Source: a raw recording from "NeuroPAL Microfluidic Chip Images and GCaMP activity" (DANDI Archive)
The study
The authors image the heads of young adult C. elegans in a microfluidic chip while presenting two odours and a salt. The NeuroPAL colour code, in a separate still image, lets neurons be identified; no names appear here.

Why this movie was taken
It is one of many recordings collected to relate neuronal activity to chemical stimuli, and was not chosen for what it shows. Worm 20190928_01 (strain OH16230) is semi-immobilized. GCaMP6s sits in the nuclei of all neurons: round spots are nuclei, brighter when calcium rises. Fine specks behind the brain are probably autofluorescent gut granules. Pulses: 160 mM NaCl at 19.8-29.8 s, 2,3-pentanedione at 79.8-89.8 s, 2-butanone at 139.8-149.8 s. Spinning-disk confocal, 4 volumes/s, 3 averaged per frame (about 0.75 s); clip 0-179.2 s, an excerpt. One grey panel is a maximum projection of 21 planes 1.5 µm apart, so nuclei at different depths can overlap. Pixels 0.267 µm; fixed contrast, gamma 0.7. Motion and bleaching are uncorrected, so shifts or slow dimming need not be activity. The picture may be rotated or mirrored.

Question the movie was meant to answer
Do any head nuclei change brightness around each chemical pulse, and if so which, when and in what direction?

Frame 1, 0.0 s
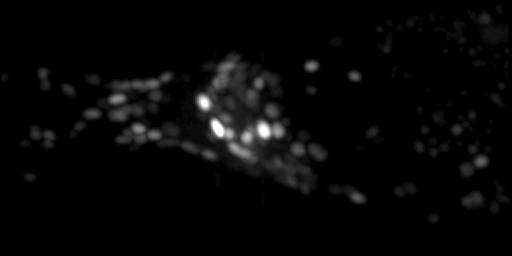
This is the head nervous system of a young adult *C. elegans*, in which sensory neurons pass chemical information through synapses in the nerve ring to interneurons and motor neurons that steer locomotion. The granule-filled region, probably gut, marks the posterior. The looser group of nuclei at the opposite end is therefore probably the anterior ganglion and pharyngeal neurons, and the sparse gap behind it is probably the nerve ring, which holds processes rather than nuclei. The dense cluster beyond would be the lateral, dorsal and ventral ganglia, with a tapering file probably leading toward the ventral cord.

In other work, amphid neurons divide the chemical labour: ASEL responds to rising salt and ASER to falling salt, with nociceptive ASH joining in at higher concentrations [PMC8429449]. Of the two AWC neurons, AWC-OFF detects 2,3-pentanedione and AWC-ON detects 2-butanone [PMC6692327]; AWC is typically inhibited by odour and rebounds on removal. AWA is excited by the related diketone diacetyl [PMC6894930]. The three pulses will test for such ON and OFF responses, plus downstream activity.

No stimulus has arrived yet, so this is baseline. Three nuclei outshine the rest, two bordering the presumed ring and one farther back, while most are dim. Those three may already have high calcium, or simply more GCaMP6s; one frame cannot distinguish these, nor identify the cells. Because their cores appear saturated, further rises there could be hidden.

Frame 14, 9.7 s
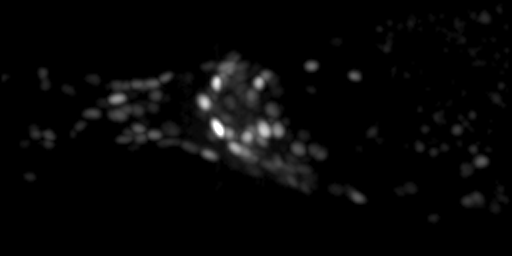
The network is changing activity state on its own, about ten seconds before the salt arrives. Two of the three brightest nuclei, one bordering the presumed nerve ring and the one farther back, lose calcium signal, mostly between 6.7 and 9.7 s. Over the same seconds, a nucleus beside the ring that had been dim becomes one of the brightest, and another across the ganglion rises more modestly. The nuclei hold their positions and neighbours change in opposite directions, so neither bleaching nor a focus shift explains this well.

The two fading cells therefore owed part of their early brightness to calcium, not just to GCaMP6s expression. The third stays saturated and remains undecided.

In other immobilized worms, interneurons and motor neurons linked to forward and backward movement alternate spontaneously in this opposed way. This is probably such a switch, though the cells are unidentified. Changes during the salt pulse must be judged against this ongoing activity.

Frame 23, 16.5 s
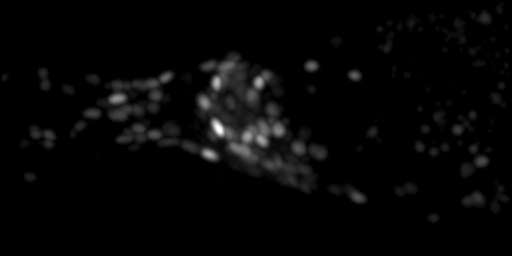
The spontaneous state change is still unfolding, and all of it precedes the salt. The fading nucleus at the ring border and the bright one farther back, probably the same two that began dimming earlier, keep losing calcium signal smoothly rather than in a step. Meanwhile a nucleus at the edge of the ring gap climbs steadily, and a small one touching the fading posterior cell overtakes it by about 14 s. Maximum projection could unmask that small nucleus, but its own signal also rises, so activation is more likely.

The saturated nucleus now shows a smaller clipped core, hinting at a modest fall. One ring-side nucleus dims by 12 s and then roughly levels off, so the opposed groups do not move in lockstep.

The slow slopes probably combine gradually changing activity with the slow decay of nuclear GCaMP6s. These nuclei enter the salt pulse already drifting, so only a break in their trends would suggest a response.

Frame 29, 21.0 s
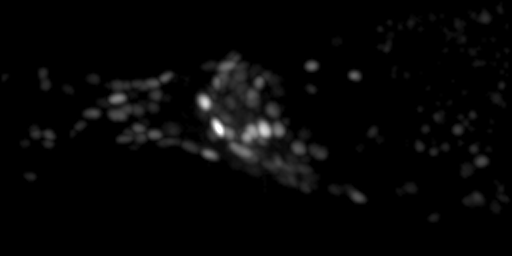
The brain enters a second, sharper switch in activity, and it begins before the salt could have caused it. By 18.7 s, about a second before the pulse, a nucleus at the edge of the presumed nerve ring and one in the posterior cluster are already gaining calcium signal. Both then climb steeply and are among the brightest by 21.0 s. Over the same seconds, two nuclei on the opposite side of the ganglion fade, as do a small one touching the riser in the posterior cluster and the one at the ring border.

Such opposed groups fit a spontaneous change of motor command, perhaps between forward and backward programs, though no cell is identified. The salt may still have boosted the rises, since they steepen around its onset. A neighbour of the posterior riser and a small isolated nucleus behind the cluster brighten mainly at 20.2-21.0 s. Their timing makes them better candidates for a salt response, but late recruitment by the switch is equally plausible.

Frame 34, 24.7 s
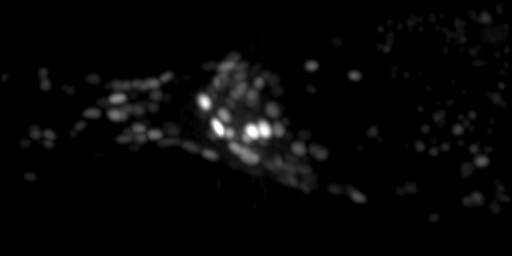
The brain recruits a further set of neurons one after another during the salt pulse. The neighbour of the posterior riser, which started up about 1 s after salt onset, climbs steeply to saturation by 22.5 s and stays there. A dim nucleus just behind the presumed nerve ring and one deeper in the ganglion follow almost together from about 21.7 s; each rises more than fourfold within 1-2 s, and the deep one is already easing by 24 s. The rear nucleus of the ventral group climbs more slowly, about doubling by 24.7 s. Ahead of the ring, a nucleus in the presumed anterior ganglion or pharynx also more than doubles, so the activity reaches beyond the main ganglia.

The fast neighbour is now the strongest candidate for a salt ON response, perhaps a sensory neuron such as ASEL, though it cannot be identified here. The abrupt deep and ring-side rises are further candidates. The slower ones could be downstream interneurons or motor neurons, but the switch that began before the salt could recruit the same cells. The small isolated nucleus behind the cluster fades again, so its response was at most brief. The ventral nucleus at the ring border keeps dimming, so the opposed pattern persists. Saturation hides whether the brightest cells are still rising or adapting.

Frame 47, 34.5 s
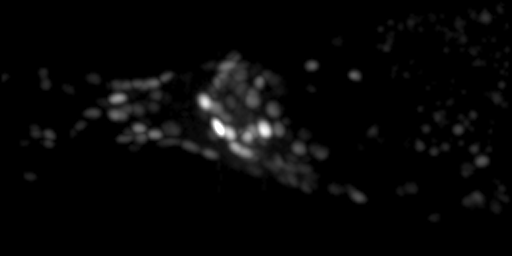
Salt removal brings a distinct set of responses on top of an otherwise steady command state. Before it, the cell nearer the ring in the saturated posterior pair loses calcium signal from about 27 s, while salt is still present, and is no longer distinct by 34.5 s; its partner stays bright. Sensory adaptation could explain that early fall, but salt removal could not have started it. A nucleus just behind the ring also fades for most of the pulse.

Within 1-2 s of the pulse ending at 29.8 s, the rear nucleus of the ventral group drops to its earlier level, having stayed high from about 24 s, so its activity follows the salt closely. Over the same second, overlapping nuclei in mid-ganglion flash, roughly tripling by 30.7 s and fading by about 33 s. A nucleus above them doubles between 30.0 and 31.5 s and stays up. The large, dim nucleus at the ring gap rises from 30.7 s. Two nuclei beside the bright ring-side cells follow more slowly, from about 31.5 s to 34.5 s.

The far-side and posterior cells have not yet switched, so a command switch does not readily explain these early rises. They are good salt OFF candidates, among which a cell like ASER would be expected, though the slower pair could be downstream. Only one salt pulse is given, so none of these links can be tested by repetition.

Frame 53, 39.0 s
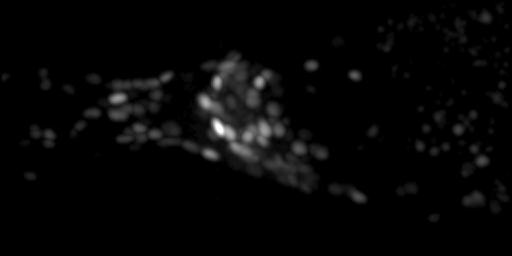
The network now seems to switch back toward its pre-salt state, with several groups changing together 5-9 s after salt removal. A nucleus on the far side of the ganglion, near the ring, rises quickly between 35.2 and 36.7 s, then levels off, while another across that side rises more modestly. The remaining bright cell of the posterior pair loses its calcium signal, mostly between 36.0 and 38.2 s, as a small nucleus touching it strengthens; unmasking may contribute. One bright ring-side cell fades steadily, and the ventral nucleus at the ring border climbs from about 36.7 s.

These are probably many of the same cells that changed around 19-21 s, now moving in reverse. That supports a reversible motor-command switch, which could be spontaneous or triggered by salt removal. Because the posterior cell stayed bright for over 6 s after the salt ended, its activity does not simply track the stimulus. The brightest ring-side nucleus remains saturated, so its activity is still hidden.

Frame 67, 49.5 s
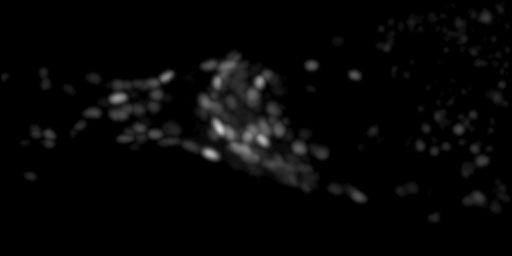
The network finishes its return to something like the pre-salt state and then settles, with no chemical being delivered. The ventral nucleus at the ring border and the small nucleus in the posterior cluster keep gaining calcium signal, the small one mostly by about 44 s, and both then change little. The ring-edge cell and the formerly bright posterior cell lose signal over the same seconds. The two risers also fell together around 21 s, so this supports a shared, reversible state, probably a motor-command state, although a slow recovery from salt would look similar.

The long-saturated ring-side nucleus finally comes off its ceiling and keeps dimming to 49.5 s, showing that calcium contributed to its brightness. Bleaching alone would not explain this, because isolated nuclei behind the brain stay nearly steady while others rise. Its fall is slower than the rises, consistent with slow calcium or nuclear GCaMP6s decay. A nucleus just ahead of the ring gap also brightens modestly, so the change may reach the anterior group.

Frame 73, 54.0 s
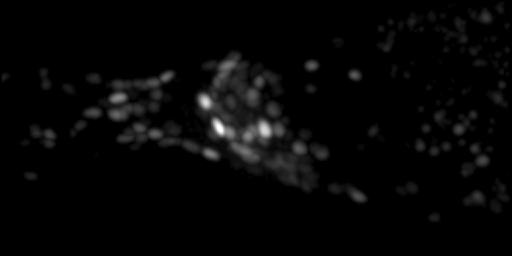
The brain flips back into the state it entered around salt onset, this time with no chemical present: salt ended about 20 s ago and the diketone is about 26 s away. The falls come first. From about 50.2 s, the ventral ring-border nucleus, the small nucleus in the posterior cluster and several far-side nuclei lose calcium signal. The ring-edge cell then climbs from about 51 s and the posterior cell touching that small nucleus from about 51.7 s, both steeply, while the formerly saturated ring-side nucleus returns to its ceiling.

This unstimulated repeat strongly favours a spontaneous switch between opposed motor-command groups, perhaps through reciprocal inhibition, over salt as the cause of the shared pattern at 19-21 s. The small isolated nucleus behind the cluster brightens modestly again, weakening its case as a salt responder. The posterior cell's ring-ward neighbour, the leading salt ON candidate, has not clearly risen so far. That keeps it a candidate, though it could still be recruited late.

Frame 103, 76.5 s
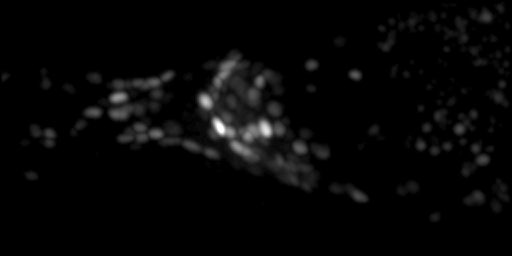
The network holds the state it entered around 51 s for the rest of this stimulus-free interval, so the coming diketone pulse will arrive within an ongoing command state. The ventral ring-border nucleus finishes its fall by about 61.5 s and stays low. The posterior cell peaks around 57.7-61.5 s, then declines slowly, and the ring-edge cell loses about a fifth of its signal by 76.5 s. Nuclei behind the brain disagree, one dimming by about a quarter and two hardly at all, so slow relaxation of activity is probable but bleaching may contribute. The saturated ring-side nucleus remains unreadable.

Smaller recruits include a dim nucleus behind the saturated cell, clearer by 57.7 s, and the front of the ventral group, stronger by about 61.5-65 s. A nucleus in the presumed anterior ganglion or pharynx more than doubles by about 67 s and then declines; it also rose at the salt pulse, when this state began, so it may follow the state rather than the salt. Some far-side nuclei rise modestly around 68-70 s without a switch.

The small isolated nucleus behind the cluster flashes at about 55, 60 and 72 s with no stimulus, so its blip at salt onset was probably spontaneous. The posterior cell's ring-ward neighbour never approaches its salt-period saturation, despite more than 20 s in this state. That strengthens it as a salt ON candidate, though spontaneous states need not recruit identical cells.

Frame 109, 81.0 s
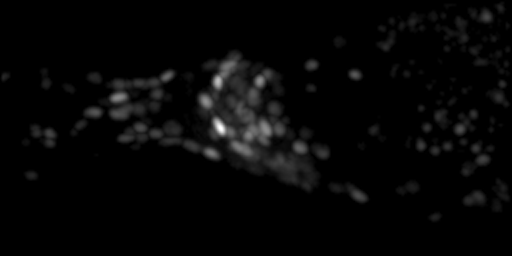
The brain starts switching back to its other command state before the diketone arrives at 79.8 s. The far-side nucleus near the ring gains calcium signal from about 77 s and levels off near 79.5 s, while the ventral ring-border nucleus climbs from about 78-78.7 s. Meanwhile the bright posterior cell and the ring-edge cell fade steadily. These are probably the cells that changed at 35-38 s, again with the far-side nucleus leading. The earlier reversal therefore need not have been triggered by salt removal, and this one cannot be attributed to the odour.

A different group appears suddenly at 81.0 s, about 1.2 s into the pulse: overlapping nuclei in mid-ganglion rise more than threefold in one frame, where they had been flat until 80.2 s. Probably the same nuclei flashed as salt ended, but not at the switches around 36 and 51 s, so their onset looks like a diketone ON response. AWA is one possibility; AWC-OFF, the known detector of this odour [PMC6692327], would be expected to fall instead, unless its response is inverted here. The large nucleus at the ring gap is also just above its baseline. A small nucleus beside the fading posterior cell brightens too, but it usually follows this command state, and unmasking could contribute.

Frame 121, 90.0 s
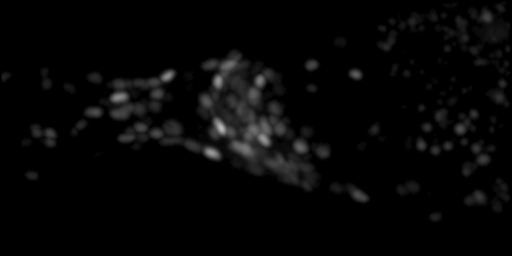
Two sets of neurons respond for as long as the diketone is present, while the brain completes its separate switch of command state. The overlapping mid-ganglion nuclei peak at about 81.7 s, roughly six times their baseline, adapt to about 60% of that peak by 84 s, then hold a slowly declining plateau through 89 s. A fast peak with a sustained remainder would suit a sensory ON neuron. The large nucleus at the ring gap rises from 81 s to nearly three times its baseline by 83 s and declines gradually, staying above baseline at 90.0 s; a dim nucleus low in the ventral group follows a similar course.

The ring-gap nucleus did not rise with the spontaneous switch at 7-16 s, and it was already falling during that at 35-39 s, so the command state does not explain it. These are the clearest diketone ON candidates so far, although there is only one pulse of it.

The slower changes follow the state cycle. The ring-edge and posterior cells keep fading, and the saturated ring-side nucleus comes off its ceiling and dims. The ventral ring-border nucleus climbs until about 85-87 s, and the small nucleus touching the posterior cell strengthens by about 84 s. A nucleus just ahead of the ring gap brightens too, as it did in this state before, so some anterior activity probably follows the command state. Odour removal is too recent to judge.

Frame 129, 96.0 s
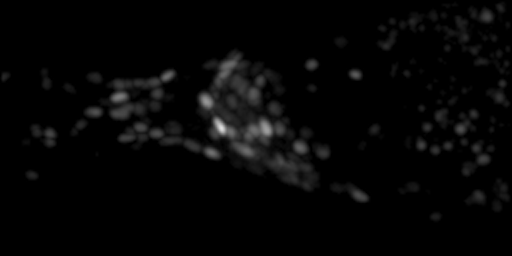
The diketone responses end with the odour, and the brain then switches back to the command state it held before. The mid-ganglion and ring-gap nuclei, both still raised at 89.8 s, fall to near baseline by about 92-93 s, so their activity spans the pulse.

The state switch begins 1-2 s after the odour ends, with falls first, as at 50 s: the far-side nucleus near the ring loses calcium signal mostly between 90.7 and 92.2 s, another far-side nucleus and the small posterior-cluster cell fade over 90.7-93.7 s, and the ventral ring-border nucleus follows after about 93 s. The ring-edge cell, the posterior cell and the formerly saturated ring-side nucleus then rise together, mainly from 93.7 to 96.0 s.

This third return, with the same cells in much the same order, again suggests mutually inhibiting command groups. Odour removal could have triggered it, but the opposite state lasted about 12-14 s both here and at 37-50 s, when no stimulus was ending, so an internal cycle explains it equally well. The nucleus ahead of the ring gap dims from about 94 s, strengthening its link to this state. No distinct OFF responder, such as AWC, stands out yet; one deep nucleus rises only slightly after 92 s.

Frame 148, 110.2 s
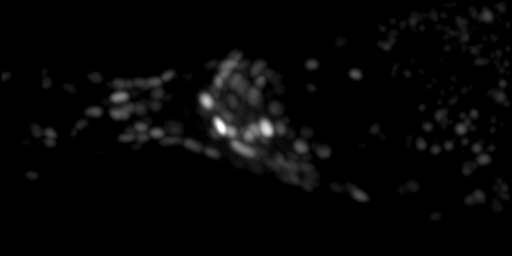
The brain completes its switch and settles into the command state, with no chemical present. The posterior cell climbs steeply to a high by about 100.5 s and holds there, the ring-edge cell peaks around the same time and then slowly fades, and the ring-side cell returns close to its ceiling. The ventral ring-border nucleus and the one ahead of the ring gap finish falling by about 100-103 s.

Later recruits repeat the earlier cycle: the dim nucleus behind the saturated cell strengthens by 98-100 s, the front of the ventral group by about 106-110 s, and some far-side ring nuclei by 110.2 s. The state thus seems to recruit cells in a reproducible order. The posterior cell's ring-ward neighbour again stays far below its salt-period level, further supporting it as a salt ON candidate.

A deep nucleus brightens at 98.2-100.5 s, then falls back to an intermediate level. It lies about 6 µm or more from the nuclei that answered the diketone, which stay at baseline here, so it is a different cell and does not tie that group to state transitions. It also brightened during the salt; with no chemical present now, it may be active in more than one context.

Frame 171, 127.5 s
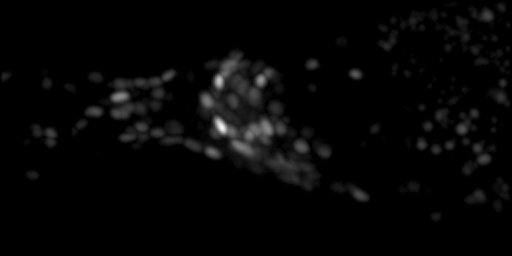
The brain again leaves the long command state without any stimulus: the diketone ended over 20 s before the change begins, and the butanone is still about 12 s away. The ring-edge cell goes on losing calcium signal gradually. The far-side nucleus near the ring makes a small false start at about 111 s, which subsides, then climbs steadily from about 117 s and more than doubles by 126 s. Another far-side nucleus follows from about 120 s and the ventral ring-border nucleus from about 124 s, and the posterior cell drops most sharply between 124.5 and 127.5 s. The formerly saturated ring-side nucleus also begins to dim.

The far-side nucleus leads here as it did at 35 and 77 s, so neither salt removal nor odour is needed for this switch. The long state lasted roughly 26-28 s both times since 50 s, suggesting a fairly regular internal cycle. If the opposite state again lasts 12-14 s, the next switch would fall close to the butanone pulse and could mimic a response.

The mid-ganglion group and the ring-gap nucleus that rose with the diketone stay at baseline through this transition. That weakens the idea that the switch itself drove them at 81 s. A separate deep nucleus, nearer the far side, flashes at about 110 and 116 s while no chemical is present.

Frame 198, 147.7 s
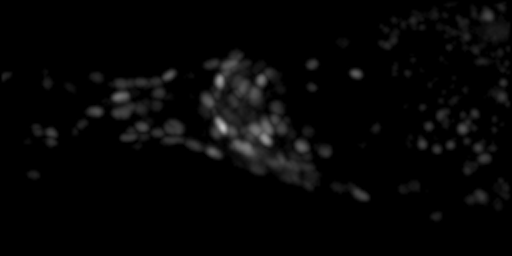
The brain switches command state twice here, the second time just after butanone arrives, and one neuron answers the odour itself. Before the odour, the far-side nucleus near the ring fades by 130.5-134.2 s and the ventral ring-border nucleus after 130.5 s, while the ring-edge and posterior cells rise to a high by 138-141 s. From about 142 to 144.7 s, within a few seconds of butanone onset, the far-side pair brightens again. The ring-edge and posterior cells then fade, and the small posterior-cluster nucleus and ring-border nucleus strengthen by 147.7 s.

The regular cycle I proposed fails: the opposite state was shorter than before, and the long state lasted only about 10 s. Butanone may have cut it short, but the irregularity began before the odour.

The large nucleus at the ring gap rises from about 141.7 s to some 2.5 times its baseline by 143 s, ahead of the main far-side rise, and stays up; a dim nucleus low in the ventral group follows. Both did the same with the diketone, and the ring-gap nucleus stayed flat at the unstimulated switch near 121-127 s. It is therefore a strong ON candidate for both odours. In two other worms given these pulses, a symmetric pair of nuclei ahead of the ring behaves similarly, rising for each odour. The mid-ganglion diketone nuclei hardly change, so they distinguish the two odours; the nucleus that flashed at 130.5-134.2 s without odour is a different one, nearer the far side.

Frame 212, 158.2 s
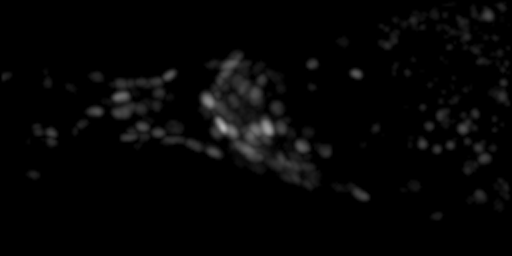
The odour response stops and the brain switches back to the other command state around butanone's removal at 149.8 s, much as it did after the diketone. The far-side pair loses calcium signal first, mostly between 149.2 and 152.2 s. The small posterior-cluster nucleus fades from 151.5 to 156 s, and the ventral ring-border nucleus dims only after about 155 s. The ring-edge, posterior and long-bright ring-side cells then rise together to 158.2 s. Two switches soon after odour offset make a stimulus influence plausible, but the same sequence occurred without odour at 50 s.

A nucleus just behind the ring-side cell flashes from 150.7 s, peaks at 151.5 s at about three times its baseline, and is gone by 154.5 s. It is a good OFF candidate, and butanone is known to be sensed by AWC-ON [PMC6692327], a cell type that typically rebounds on odour removal. A neuron active briefly at transitions would look alike, but no such flash came with the switches at 50 or 94 s. Its place in the projection matches that of the nucleus that rose about 2 s into the salt pulse, so one cell may answer both, or two may overlap in depth.

The large ring-gap nucleus falls to baseline between 149.8 and 151.5 s, so its activity spans the odour. It did the same when the diketone ended, but did not follow the far-side group through its unstimulated rise and fall around 117-134 s. The odour rather than the command state therefore explains it best.

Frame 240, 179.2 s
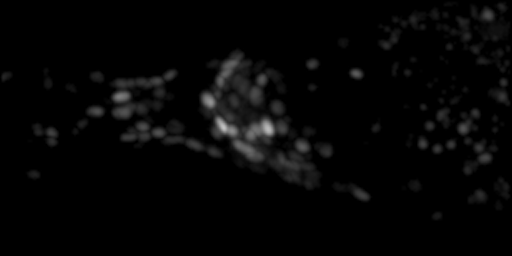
The brain completes its switch and then holds the command state for the rest of the clip, with butanone gone for almost 30 s by the end. The posterior cell climbs steeply to its peak by about 165 s and then declines slowly, while the ring-edge cell peaks around 162-165 s and fades gradually. The ventral ring-border nucleus finishes its fall by about 165 s and stays low, and the nucleus ahead of the ring gap is dimmer by then too.

Late recruitment follows the earlier pattern: the front of the ventral group strengthens from about 168 s, and some far-side ring nuclei by 175-179 s. This order has now recurred in three long episodes, two following odours and one with no recent pulse, so it probably reflects internal network dynamics rather than a delayed odour response.

The posterior cell's ring-ward neighbour again stays well below its salt-period level, leaving it the best salt ON candidate. The flashing nucleus seen at 151.5 s does not visibly return, but with a single butanone pulse its OFF role remains untested.

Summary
In the worm's head, sensory neurons feed interneurons and motor neurons through the nerve ring, and nuclear GCaMP6s reports calcium in their cell bodies. Two layers of activity appear here. The larger is ongoing: two opposed groups alternated, ring-edge, posterior and long-bright ring-side cells against far-side, ventral ring-border and small posterior-cluster cells. They are probably motor-command groups; in other restrained worms, AVA and RME neurons, linked to backward and forward movement, are anticorrelated in this way [PMC13661047]. No cell is identified here and behaviour is not visible.

The first group was bright at 0 s, gave way over about 7-16 s, and returned at 19-21 s, starting before the salt. It faded again from about 35 s, returned at 51-54 s with no chemical present, and held until the next switch began near 77 s, before the diketone. It returned at 94-100 s, yielded at about 117-127 s, recovered by 138 s, switched off just after butanone onset (142-147 s) and returned at 150-160 s, lasting to 179 s. Durations varied, so the cycle is irregular. The second layer, smaller but time-locked to the chemicals, involved other cells.

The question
Yes, several nuclei changed around each pulse, apart from the command cycle. For salt, the posterior cell's ring-ward neighbour rose from 21.0 s, saturated by 22.5 s and fell from about 27 s; a rear ventral nucleus stayed up from about 24 to 30 s and dropped within 2 s of removal; ring-side and deep nuclei rose from 21.7 s. After salt removal, mid-ganglion nuclei flashed at 30-32 s, a nucleus above them doubled by 31.5 s, and the ring-gap and two ring-side nuclei rose over 30.7-34.5 s. For the diketone, the mid-ganglion nuclei rose about sixfold at 81-82 s, adapted, and stayed raised until the odour ended. The large ring-gap nucleus and a low ventral one rose for both odours (about 81-91 and 142-151 s). One ring-side nucleus flashed at 150.7-152 s after butanone. The ring-gap and mid-ganglion cells stayed flat at the unstimulated switches near 51 and 121-127 s, so command state does not explain them. Each chemical came only once, and saturation, bleaching and overlap limit sizes and identities.

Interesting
1. The ring-gap nucleus, probably in the anterior ganglion, rose 2.5-3 fold for both odours, and in two other worms a symmetric pair ahead of the ring did likewise. An odour signal may thus reach neurons outside the amphid group, directly or through synapses. That it follows the odour is fairly certain; the route is not. Identify it by NeuroPAL, then repeat the pulses in mutants lacking synaptic release (*unc-13*).

2. Switches have a repeatable order. A far-side nucleus led changes near 35, 77, 117 and 142 s, and the front of the ventral group strengthened late in three long episodes. This could mean that one cell promotes switching, or merely reports it early. The order is fairly certain, its cause is not. Identify the cell, then silence or activate it optogenetically.

3. Returns began within about 2 s of both odour removals, and butanone onset preceded another switch. Odour may bias the timing of an internal cycle. Confidence is low, since similar switches occurred unstimulated. Deliver many randomly timed pulses and blanks, and compare switch probability, including in chemosensory mutants.

